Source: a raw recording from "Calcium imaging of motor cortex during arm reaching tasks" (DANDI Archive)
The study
Neurons in the supplementary motor area (SMA) and primary motor cortex of rhesus macaques express a fluorescent calcium indicator and are imaged with a head-mounted miniature microscope through an implanted lens, at rest and during a simple arm reaching task.

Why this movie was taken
It is one of the collection's recordings, not picked for what it shows, and may be uneventful. It is an arm reaching session in SMA of awake 4-year-old male monkey U; no reach times are given. One-photon imaging at 10 Hz, 475 nm excitation; the indicator is not named and brightens when a neuron is active. Left: raw fluorescence, mostly out-of-focus glow, fixed contrast. Right: same field as each pixel's change from its clip median, smoothed, diffuse change subtracted, relative to local brightness with dim pixels damped, 0 (black) to +0.8% (white); active neurons appear as bright spots, faint speckle is noise. Decreases are not visible on the right. The clip runs 0 to 59.6 s in 150 frames (raw frames 1401-2000 of 7497, 4 averaged per frame, pixels binned 3x3), the minute richest in the authors' detected events. No motion or bleaching correction; scale unknown; view may be rotated or mirrored.

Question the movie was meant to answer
Which neurons in the SMA field become active during a reaching session, when, and are they active singly or in groups?

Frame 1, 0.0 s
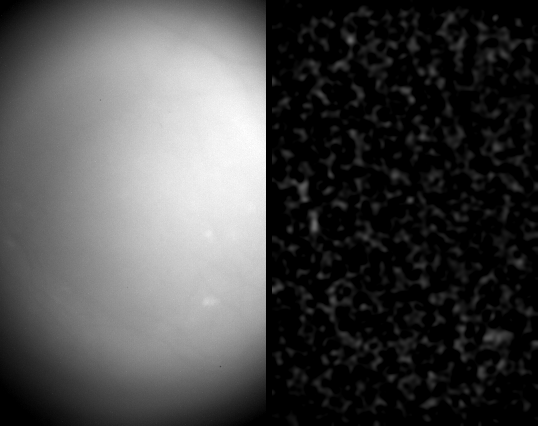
The supplementary motor area (SMA) lies on the medial frontal cortex, and its neurons help prepare, start and sequence voluntary movements, projecting to primary motor cortex, the spinal cord and the basal ganglia. When one of these neurons fires, voltage-gated calcium channels open and calcium enters the cell body. The indicator binds that calcium and brightens, then fades over roughly a second or so as pumps and buffers clear it, so a burst of spikes should appear as a fast rise and slower decay in one soma-sized spot. Other work finds SMA neurons tuned to different phases of a reach, so they could light up singly, in sequence or together; without reach times, this clip can show only the grouping.

At the start the population looks quiet. No soma-sized spot stands clearly above the speckle, and only two faint elongated patches near one margin exceed it; these could be weak activity, but their shape fits slight tissue or vessel movement as well. In the raw view, diffuse fluorescence from out-of-focus cells and neuropil dominates. Two small bodies stay distinct within it but give no strong change signal, so they are probably strongly labelled cells with high resting fluorescence rather than neurons firing now.

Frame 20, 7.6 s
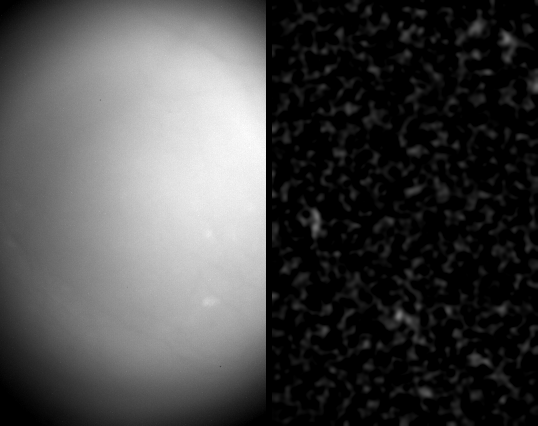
A few SMA sources are probably active weakly, each on its own schedule, without a coordinated population burst. The clearest comes early: a soft source in the upper field, on the side away from the resting-bright bodies, brightens by 1.6 s, holds through 2.0 s and fades from 2.4 s. Its soft outline and rise-and-fall over about a second fit a defocused cell, or a patch of neuropil, firing a short burst. A source cut off by the side margin, on the resting-bright bodies' side, brightens with it at 1.6 to 2.0 s and again, alone, at 6.8 to 7.2 s. That recurrence fits a cell firing intermittently, although an edge source is less secure.

A compact lower-central spot flashes at 2.4 s, again at 4.0 to 4.4 s and near the same place at 7.6 s, dropping to noise between. A neighbour is briefly bright at 4.0 s, and faint spots near the upper margin at 7.6 s could be other cells, though all are small enough for noise or slight movement to explain.

One elongated patch from the first note persists throughout, so a single brief transient cannot account for it; a displaced vessel or slow drift is likelier. The two resting-bright bodies still show no clear transient. The rim brightening at 6.4 s suggests a field-wide shift, not synchronous firing.

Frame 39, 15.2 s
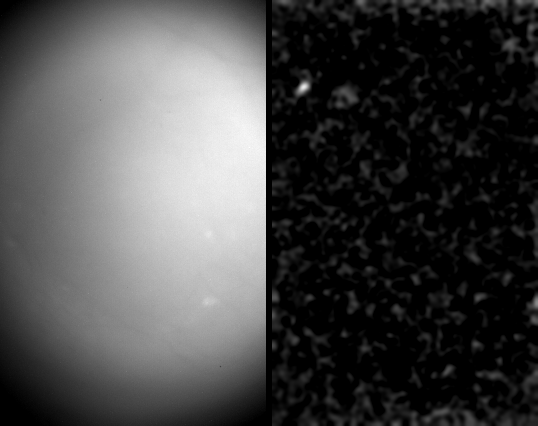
Individual SMA neurons are now firing clearly, and they do so one after another rather than as a group. A cell near the upper margin, only faint at 7.6 s, strengthens at 8.8 s, peaks in these samples at 10.0 s, dims by 11.2 s and is lost by 12.8 s. So one of the upper-margin spots I had allowed might be noise was probably the start of a real transient. A climb over more than two seconds suggests calcium summing over repeated spikes, faster than it was cleared.

By 15.2 s a different neuron, on the opposite side of the upper field, has become bright from nothing visible at 14.0 s, implying a fresh burst. The broader, dimmer patch beside it could be a deeper, defocused cell, or neuropil, active at the same time. The lower-central candidate has fallen silent.

The elongated patch fades after 10.0 s and is gone by 15.2 s, still fitting slow drift, though prolonged activity is possible. Without reach times, this sequence cannot be tied to movement.

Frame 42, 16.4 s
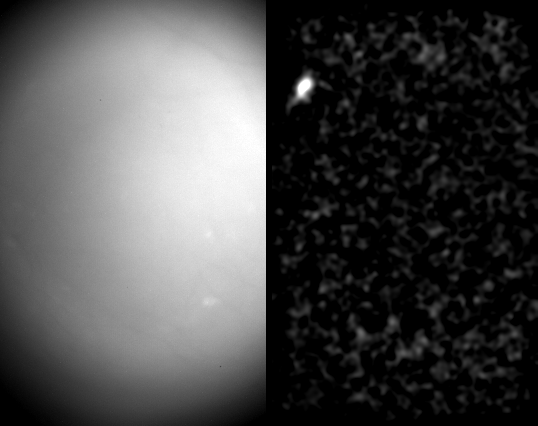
The neuron that had just switched on in the upper field is still firing, and calcium is building up in its soma. Its signal holds roughly level to 15.6 s, then climbs through 16.0 s to the top of the display range at 16.4 s, so its true peak may be higher. A rise lasting more than a second points to a spike train, or successive bursts, adding calcium faster than pumps and buffers remove it. The rise is small in percentage terms because out-of-focus glow dilutes it, so it does not imply weak firing. The short tail beside the soma could be a proximal dendrite, but scattered light or slight movement fits too.

The dimmer neighbouring patch fades as this cell brightens, so they were at most briefly co-active. No other cell clearly joins in, which again favours single-cell activity. The raw glow also rises broadly, which could reflect neuropil activity, blood-flow change or movement, but this cell's local increase stands out beyond it.

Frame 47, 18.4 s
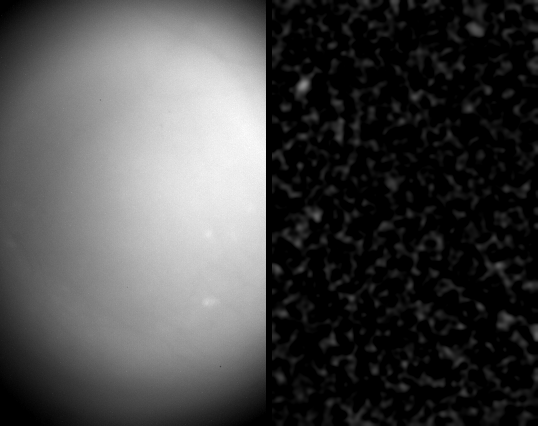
The upper-field neuron has probably stopped its main burst, and its soma is now clearing calcium. Its signal stays at the display ceiling through 17.2 s while the saturated core shrinks, drops sharply by 17.6 s, then declines more slowly to a modest spot at 18.4 s. This fits firing that ends or slows sharply, after which pumps and exchangers remove calcium and the indicator releases what it had bound. Some continued spiking could be prolonging the tail, and saturation prevents a reliable decay-time estimate.

A second, weaker source appears at 17.2 s near the opposite lower margin, persists through 18.0 s and has largely faded by 18.4 s. It may be another neuron firing as the first declines, although its changing outline also fits defocused neuropil or movement. Their signals overlap but their onsets do not, so this is not a synchronous burst. The raw glow also falls back somewhat; with no reach times, its cause remains open.

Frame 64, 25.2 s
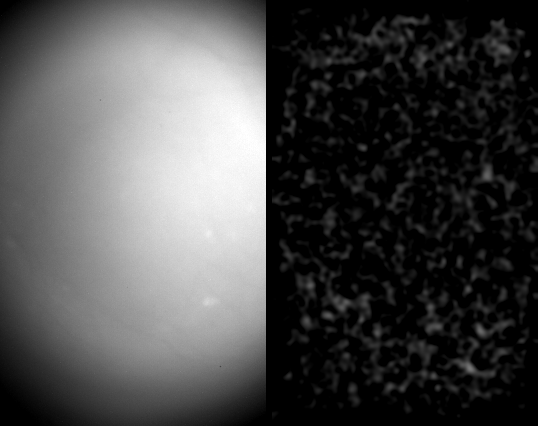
The sampled SMA population has returned to a mostly quiet state. The upper-field neuron, still a modest spot at 18.4 s, has lost its signal by 19.6 s and does not visibly restart, consistent with its soma clearing calcium after the burst. The lower-margin source has also faded, and no comparably strong soma-sized transient replaces either.

The lower resting-bright body shows its first hint of change, a faint spot at 20.8 s and a brighter, crescent-like one at 24.0 s, gone by 25.2 s. Weak firing is possible, but a small tissue shift would also brighten one edge of a strongly labelled cell, and the crescent shape favours that. The brief streak in the upper field at 22.8 s fits vessel or tissue movement better than a soma.

At 25.2 s the raw glow is brighter, with weak, patchy change in broad upper and lower bands. This is probably haemodynamic, movement-related or diffuse neuropil signal rather than a resolved group of neurons firing together.

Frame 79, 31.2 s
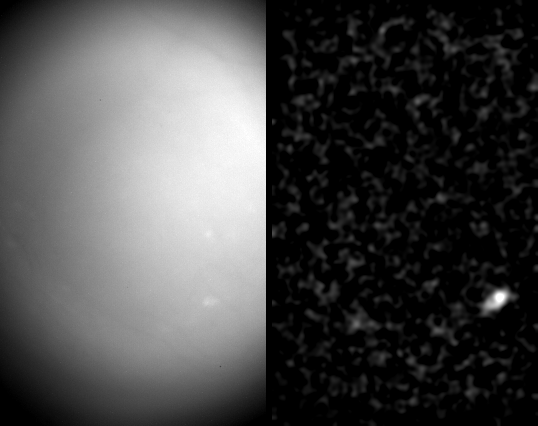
A neuron beside the lower resting-bright body has begun a strong burst, and calcium is still accumulating in its soma. Its signal is absent at 29.2 s, a broad crescent at 30.4 s and a bright spot near the display ceiling from 30.8 to 31.2 s. Local brightening while the raw glow dims slightly argues against a field-wide change, and the body itself barely moves. The burst is centred more than a soma-width from the 24.0 s crescent, which lay on the body, so it gives no support to that crescent having been earlier firing by this cell.

Before this, separate sources take short turns. A compact upper-field soma flashes at 25.6 s, with a weaker source below it. A softer source nearer the upper margin rises by 26.4 s, peaks at 26.8 s and fades by about 28.4 s, probably a modest or slightly defocused transient. A mid-field spot is present from 26.8 to 27.6 s, long enough for a short burst; a dimmer one lower down at 27.6 to 28.0 s is less certain. A small lower-field spot brightens from 29.6 to 30.4 s.

The source at the side margin flares at 30.4 s and is faint by 31.2 s. It is at the site active near 1.6 and 7 s, so the same cut-off cell is probably firing again, overlapping the new burst only briefly.

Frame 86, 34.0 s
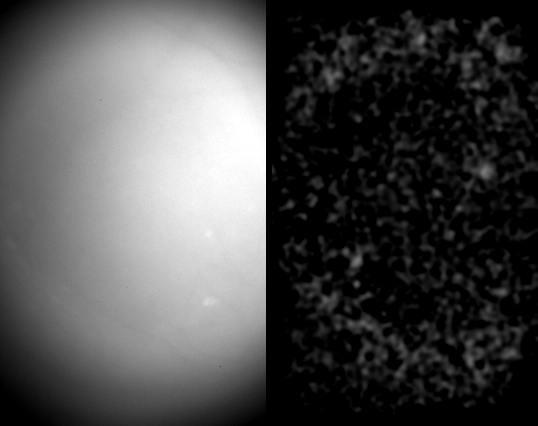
The neuron beside the lower resting-bright body has ended its main burst, and its soma is clearing calcium. Its signal is still strong at 31.6 s, much weaker by 32.0 s, a faint remnant at 32.8 s and indistinct from noise by 33.6 s. That decay fits pumps and exchangers removing calcium with little further spiking. The resting-bright body itself looks similar and shows no obvious displacement between the burst and its end, which favours a separate, adjacent cell over movement of a bright edge.

As this signal disappears, a weaker source rises near the opposite end of the same side of the field, absent at 33.2 s but present at 33.6 and 34.0 s. Its soft outline suggests a modest or defocused cell. A faint mid-field patch also recurs at one site from 31.6 s, possibly low-rate firing or neuropil.

At 34.0 s the raw glow rises and the upper and lower bands return, as at 25.2 s, so the bands probably track a field-wide change, not a neuronal ensemble.

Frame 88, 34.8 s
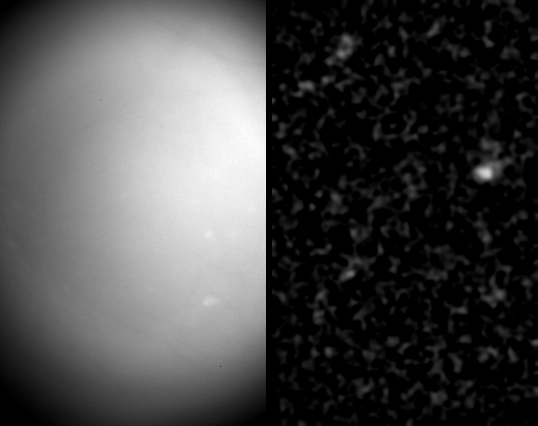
A neuron on the upper part of the same side as the lower resting-bright body has moved from weak activity into a strong burst, and calcium is probably still building up in its soma. Its soft spot at 34.0 s changes little by 34.4 s, then becomes a compact bright core by 34.8 s. That abrupt step suggests a sudden increase in firing after a few scattered spikes, with calcium entering faster than it can be cleared. The signal grows while the raw glow dims, so a field-wide brightening cannot explain it. The fainter halo could be scattered light, a proximal dendrite or a neighbouring cell.

The upper and lower bands weaken and disappear as the glow falls, which supports treating them as a field-wide change. A dimmer patch near the opposite upper margin stands out at 34.8 s, at a site that was also bright at 33.6 s. That makes a second, defocused cell with low-rate activity more plausible than noise, though its overlap with the burst is weak. The clear pattern remains one neuron bursting at a time.

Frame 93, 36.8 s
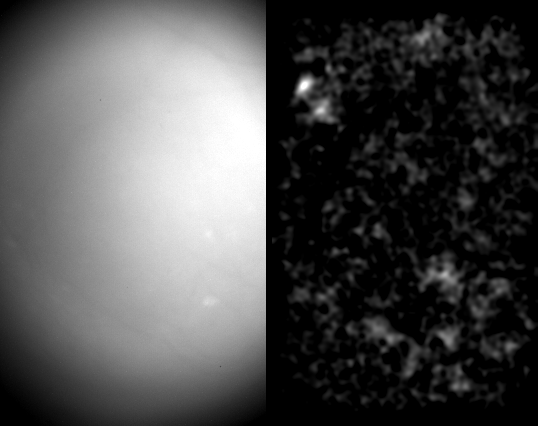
Activity has passed from one SMA neuron to another, and the new one is probably a cell already seen. The side neuron's burst has ended: its compact core shrinks by 35.2 s, softens into a dim patch through 36.4 s and is indistinct by 36.8 s, as expected while pumps clear calcium. As it decays, a neuron on the opposite side of the upper field goes from nothing visible at 35.2 s to a bright spot at 35.6 s, reaches the display ceiling by 36.0 s, appears largest at 36.4 s and remains bright at 36.8 s. Such a steep, sustained rise fits a strong spike train. Its site matches that of the neuron that burst around 15 to 17 s, so the same cell has probably fired a second burst about 20 s after the first.

Just beside it, a broader source is faint at 36.4 s and clear at 36.8 s, probably a second, slightly defocused cell joining about a second later. This neighbour was silent during the earlier burst, so it is unlikely to be scattered light from the bright soma. Soft patches also appear across the lower field at 36.8 s, but the raw glow brightens simultaneously, so neuropil, blood-flow change or movement could explain them as well as several deeper neurons. They are not yet evidence of a population burst.

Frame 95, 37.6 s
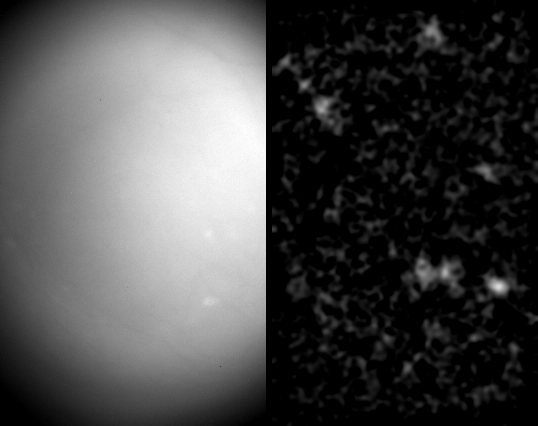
Several SMA neurons are now probably active together, though they started at different times. The first upper-field neuron is clearing calcium: its core shrinks by 37.2 s and is only a faint spot at 37.6 s, so its burst has probably ended. Its broader neighbour stays active, more weakly than at 36.8 s, which supports a separate cell with its own firing.

Near the lower resting-bright body, a cell rises from a diffuse patch at 37.2 s to a compact bright soma at 37.6 s, fitting a fresh burst. Its centre lies most of a soma-width from that of the neuron that fired at 31.2 s, while the body itself has hardly moved. It is therefore probably a different cell lying close to the first.

Most soft lower-field patches fade as the raw glow dims, so these were probably field-wide change. One instead persists and resolves into two adjacent spots, suggesting two somewhat defocused cells, and a patch at the upper margin also outlasts the glow. This is the clearest overlap of sources so far, a small staggered group rather than a synchronous population burst; its relation to reaching remains unknown.

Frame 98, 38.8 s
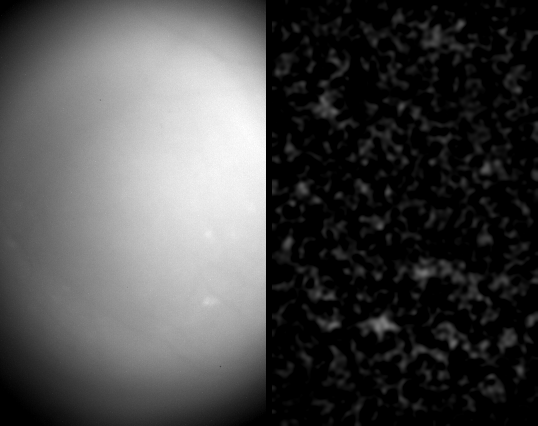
The small, staggered group is dispersing, with each SMA neuron falling silent on its own schedule. The cell near the lower resting-bright body drops from a compact bright soma to a dim patch by 38.0 s and is lost in the noise by 38.4 s, fitting a brief burst whose calcium is quickly cleared, although a small movement could also sharpen such a fall. Of the two adjacent lower-field sources, one is weak by 38.0 s and the other stays distinct until 38.4 s before fading. Their different time courses support two separate cells, the second probably firing longer. The broader upper-field neighbour declines more gradually and is still faintly visible at 38.8 s, so some spiking may continue there.

A new source deeper in the lower field emerges from diffuse signal at 38.4 s into a modest spot at 38.8 s. It outlasts the patchy signal around it, so it may be another defocused neuron starting to fire, but one clear sample leaves this uncertain.

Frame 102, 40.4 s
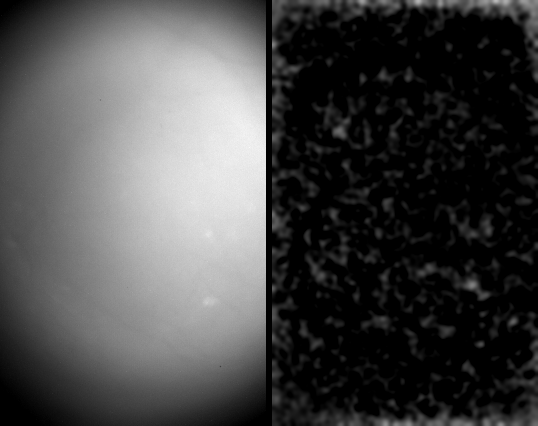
The SMA population has mostly gone quiet after its staggered group of bursts, with the remaining neurons probably clearing calcium. The deep lower-field source weakens sharply by 39.2 s, leaves a ragged remnant at 39.6 s and is barely above noise by 40.4 s. That supports at most a short, modest burst in a defocused cell rather than the start of a strong one. A smaller spot a few soma-widths away appears at 39.2 and 39.6 s, then fades; it sits where a spot brightened near 30 s, so a weakly firing cell is plausible. The broad upper-field neighbour is also lost by 40.0 s.

On the other side of the lower resting-bright body from the earlier bursts, a faint patch at 40.0 s becomes a small spot at 40.4 s. Its position rules out a restart of the cell that fired at 37.6 s; a different neuron could be starting weakly, but the signal is slight.

The raw glow dims as a bright rim develops at all margins; this is probably a field-wide haemodynamic, movement or illumination change left by background subtraction, not neurons firing around the edge.

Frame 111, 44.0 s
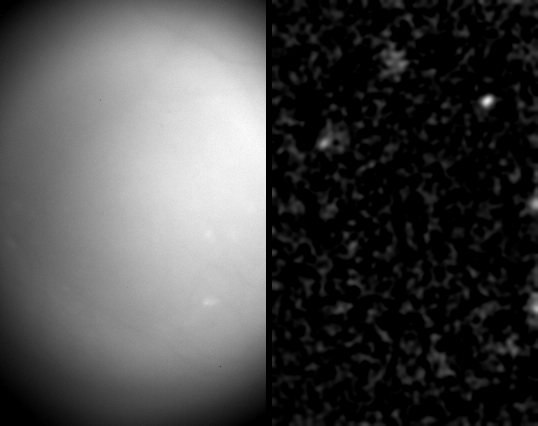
After more than two seconds of near silence, several SMA sources have become active almost together, the closest thing yet to a group event. The small spot near the lower resting-bright body fades by 40.8 s and leaves only flicker, so no burst followed there. A source at the side margin, level with that body, comes on first at 43.2 s and is strongest at 43.6 s. By 44.0 s a second margin source and two upper-field spots on opposite sides have joined it, the brightest a compact soma. That soma is at the site of the one that flashed at 25.6 s, so it is probably the same neuron firing again. A diffuse patch near the upper margin, emerging from 43.6 s, may be a deeper cell or neuropil.

Onsets this close at separated sites suggest shared input, though chance overlap is possible and their order within 0.8 s is unresolved. The raw glow brightens from a low point, but it cannot easily create compact spots, and the resting-bright bodies hold their position, which argues against movement. The margin sources are less certain: they are cut off, and the first came on while the glow was lowest, when the rim tends to brighten. A link to reaching remains untested.

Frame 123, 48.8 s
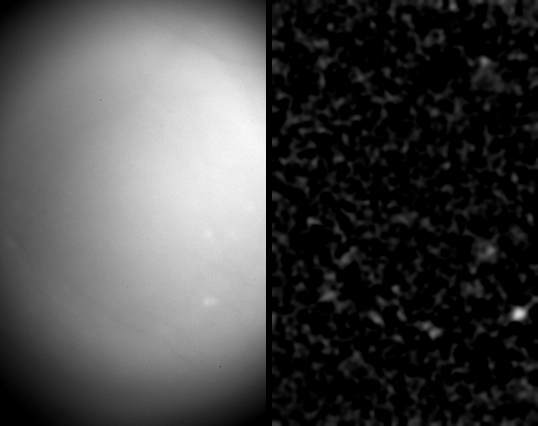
The near-simultaneous SMA group event was brief. The compact upper-field soma drops abruptly by 44.4 s but keeps a faint signal to 45.6 s, so some low-rate firing may continue there. The opposite upper-field spot is soft by 44.4 s, and the upper of the two margin sources is lost by 44.8 s. These falls fit short bursts followed by calcium clearance, and their nearly joint timing is compatible with a brief shared input. The lower margin source declines more slowly, still visible at 45.6 s, so at least some sources follow their own time course.

After a short lull, single sources return one by one. A compact spot on the side of the field away from the resting-bright bodies is bright at 46.8 s and fading at 47.2 s, probably a short burst. At 47.2 s an upper-field source near the earlier compact soma flashes and is weak by 47.6 s, probably a separate neighbour. A neuron between the lower resting-bright body and the side margin starts by 48.4 s and is compact and bright by 48.8 s, suggesting a fresh burst. Weaker patches accompany it, including one near the upper resting-bright body and one nearer the upper margin at a different site from the 47.2 s source, but one sample cannot establish co-activity.

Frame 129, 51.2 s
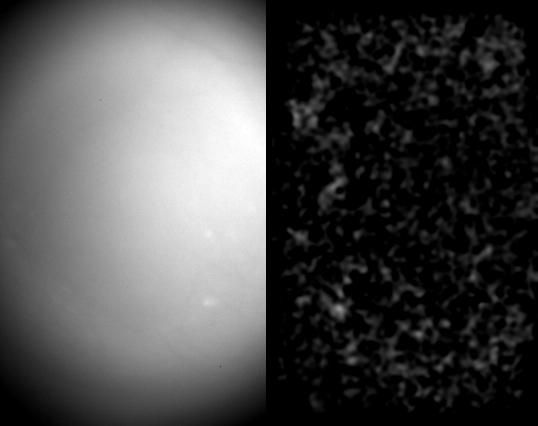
Three sources on the same side of the SMA field are active together for about half a second, then clear calcium at different rates. The neuron between the lower resting-bright body and the margin stays bright to 49.2 s, drops sharply by 49.6 s and leaves only a faint trace, as expected after a short burst. The patch near the upper resting-bright body, uncertain at 48.8 s, strengthens at 49.2 s and persists to 50.4 s, so its co-activity is now better supported. It lies about a soma-width beyond that body, so movement of the body's edge is an unlikely source. A compact source nearer the upper margin, weak at 48.8 s, peaks at 49.2 s and lasts to about 50.4 s; it is at the site active near 27 s, so that cell is probably firing again. Their overlap fits partly shared input with separate firing durations.

Across the field, a broad, mottled patch emerges from 49.2 s and lingers to 51.2 s, more like defocused cells, neuropil or a vessel than one soma. At 51.2 s the raw glow brightens and diffuse patches spread, probably a field-wide change; a lower spot within them, already faint at 50.8 s, could be a cell starting to fire.

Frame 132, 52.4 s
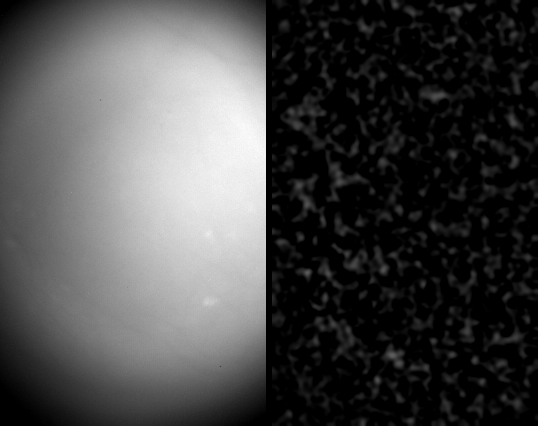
The SMA field has returned to near silence, with no neuron building a sustained calcium transient. The lower spot I suggested at 51.2 s might be a cell starting to fire has lost its compact core by 51.6 s, so it was at most a very brief event and more likely part of the field-wide change. Another small lower-field spot appears only at 51.6 s and is gone by 52.0 s, too fleeting to separate a few spikes from noise or movement.

The diffuse patches weaken as the raw glow dims, again tying them to haemodynamic, movement-related or widespread neuropil change rather than a firing ensemble. The mottled patch on the side opposite the resting-bright bodies fades but leaves faint, irregular traces to 52.4 s. Its slow time course and lack of a soma-like core favour neuropil or a vessel over one bursting cell. A soft, elongated upper-field patch at 52.4 s could be weak defocused activity, but one sample cannot establish it.

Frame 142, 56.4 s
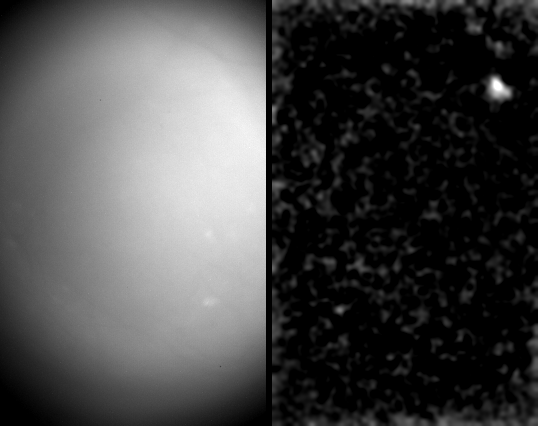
A single SMA neuron has broken nearly three seconds of quiet with a strong burst, and calcium is probably still accumulating in its soma. Its site, high in the field on the same side as the resting-bright bodies, shows a soft patch by 55.6 s, a clear spot at 56.0 s and a compact core near the display ceiling by 56.4 s. It is the site that flashed briefly at 47.2 s, so the same cell is probably firing again, now much more strongly; it is well separated from the neuron that burst at 34.8 s. The raw glow is low meanwhile, so field-wide brightening cannot explain it. Two faint spots toward the upper margin are too weak to count as co-active cells.

Earlier, two small lower-field spots appear at 53.6 s. One lies close to the spot seen at 51.6 s, and the other is also faintly visible at 52.8 and 55.2 s, so weakly firing cells are a little more likely than noise. The upper-field patch from 52.4 s recurs weakly at 53.6 and 55.2 s, possibly low-rate defocused activity.

The margins brighten as the glow dims, as at 40.4 s, supporting a field-wide origin for the rim.

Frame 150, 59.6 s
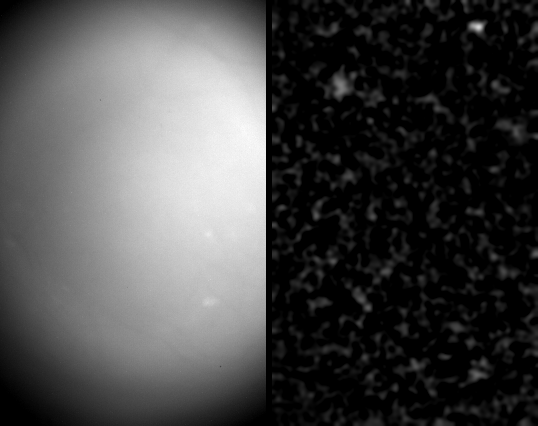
Activity is passing between SMA neurons again, in overlapping turns. The neuron that burst at 56.4 s stays near the display ceiling at 56.8 s, then falls to a dim patch by 58.0 s and is almost lost by 59.6 s, as expected when firing slows and pumps clear calcium. The slow tail could include some residual spikes.

One of the two faint upper-margin spots I discounted at 56.4 s was probably the start of a real transient: it strengthens by 56.8 s, peaks around 58.0 s and remains distinct at 59.6 s. This outlasts a single brief transient, so that cell probably keeps firing. It sits at the site of the neuron that peaked at 10.0 s, so the same cell has probably burst again after some 48 s. Across the upper field, a broader, dimmer source emerges faintly at 58.0 s and persists from 58.4 s, probably a defocused cell or local neuropil.

Staggered onsets and separate decays argue against one synchronous burst. Over the minute, neurons fired mostly singly or in small, brief overlaps, and several of the same sites fired more than once; their relation to reaching remains untested.

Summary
SMA neurons help prepare and sequence movements. When one spikes, calcium enters its soma and brightens the indicator, then pumps and buffers clear it. The signal therefore follows spiking with a lag and does not count spikes.

The population began nearly quiet, with a soft source and a margin source at 1.6–2.4 s before a clear transient peaked near 10 s. Another neuron burst from 14.8 to 17.2 s and cleared by 19.6 s. After a lull, short transients took turns at 25.6–28 s, then single strong bursts came near 31.2 s, beside the lower resting-bright body, and at 34.8 s on the same side. At 35.6–38.8 s a second burst at the 15 s site led into the largest overlap, a staggered group of several sources. Several separated sources rose almost together at 44.0 s, and about three overlapped at 48.8–49.2 s. Another strong burst came at 56.4 s, overlapping with the 10 s cell, active again to 59.6 s. Most compact transients rose within a second or so and faded within one to three.

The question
The movie answers this partly. It shows where and when the brightest sources became active: mostly singly (16.4, 31.2, 34.8, 56.4 s), sometimes in small overlaps (36.8–37.6, 44.0, 48.8–49.2, 59.6 s). Several sites fired more than once: pairs at about 10 and 58 s, 15 and 36 s, 25.6 and 44.0 s, 27 and 49 s, and 47 and 56 s each share a position, so they are probably the same cells. No burst across the whole population was resolved. The 44.0 s event is the best candidate for near-synchrony. The bright bodies moved by no more than about a tenth of a pixel then, so movement is unlikely, but chance could explain it and its margin sources are insecure.

Dim or deep cells, decreases and precise firing order are poorly resolved, and some sources may be neuropil. Without reach times, no activity can be assigned to reaching, and a minute chosen for its many events cannot give typical activity rates.

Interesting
1. Neighbouring sources were active with offset timing: beside the upper-field burst, a second source joined about a second later and outlasted it (36.4–38.8 s). The same neuron burst near 16 s without this neighbour, so scattered light is unlikely and any coupling is not fixed. They may share local input at times, or the second may be neuropil. Confidence is low to moderate. Source separation and shuffled-onset tests of pair timing across the full session would test this.

2. The two resting-bright bodies showed no clear transients of their own, though separate cells about a soma-width away fired, at least two of them beside the lower body (31.2 and 37.6 s). Brief crescents on the lower body could be sub-pixel movement of its bright edge. The bodies could be over-labelled, unhealthy or simply silent neurons. Confidence is moderate that they lacked strong transients, low about why. Full-session traces, then histology for nuclear filling, would help.

3. The field-wide glow rose and fell, peaking during both bursts of the upper-field neuron (16.8, 36.8 s) but also rising without a strong resolved burst (34.0, 51.2 s), and it was low during the 56.4 s burst. Arousal, blood flow, movement or neuropil activity could drive it. Confidence is moderate that it is field-wide, low about cause. A calcium-independent reference channel with pupil, pulse, motion and reach records could separate these.

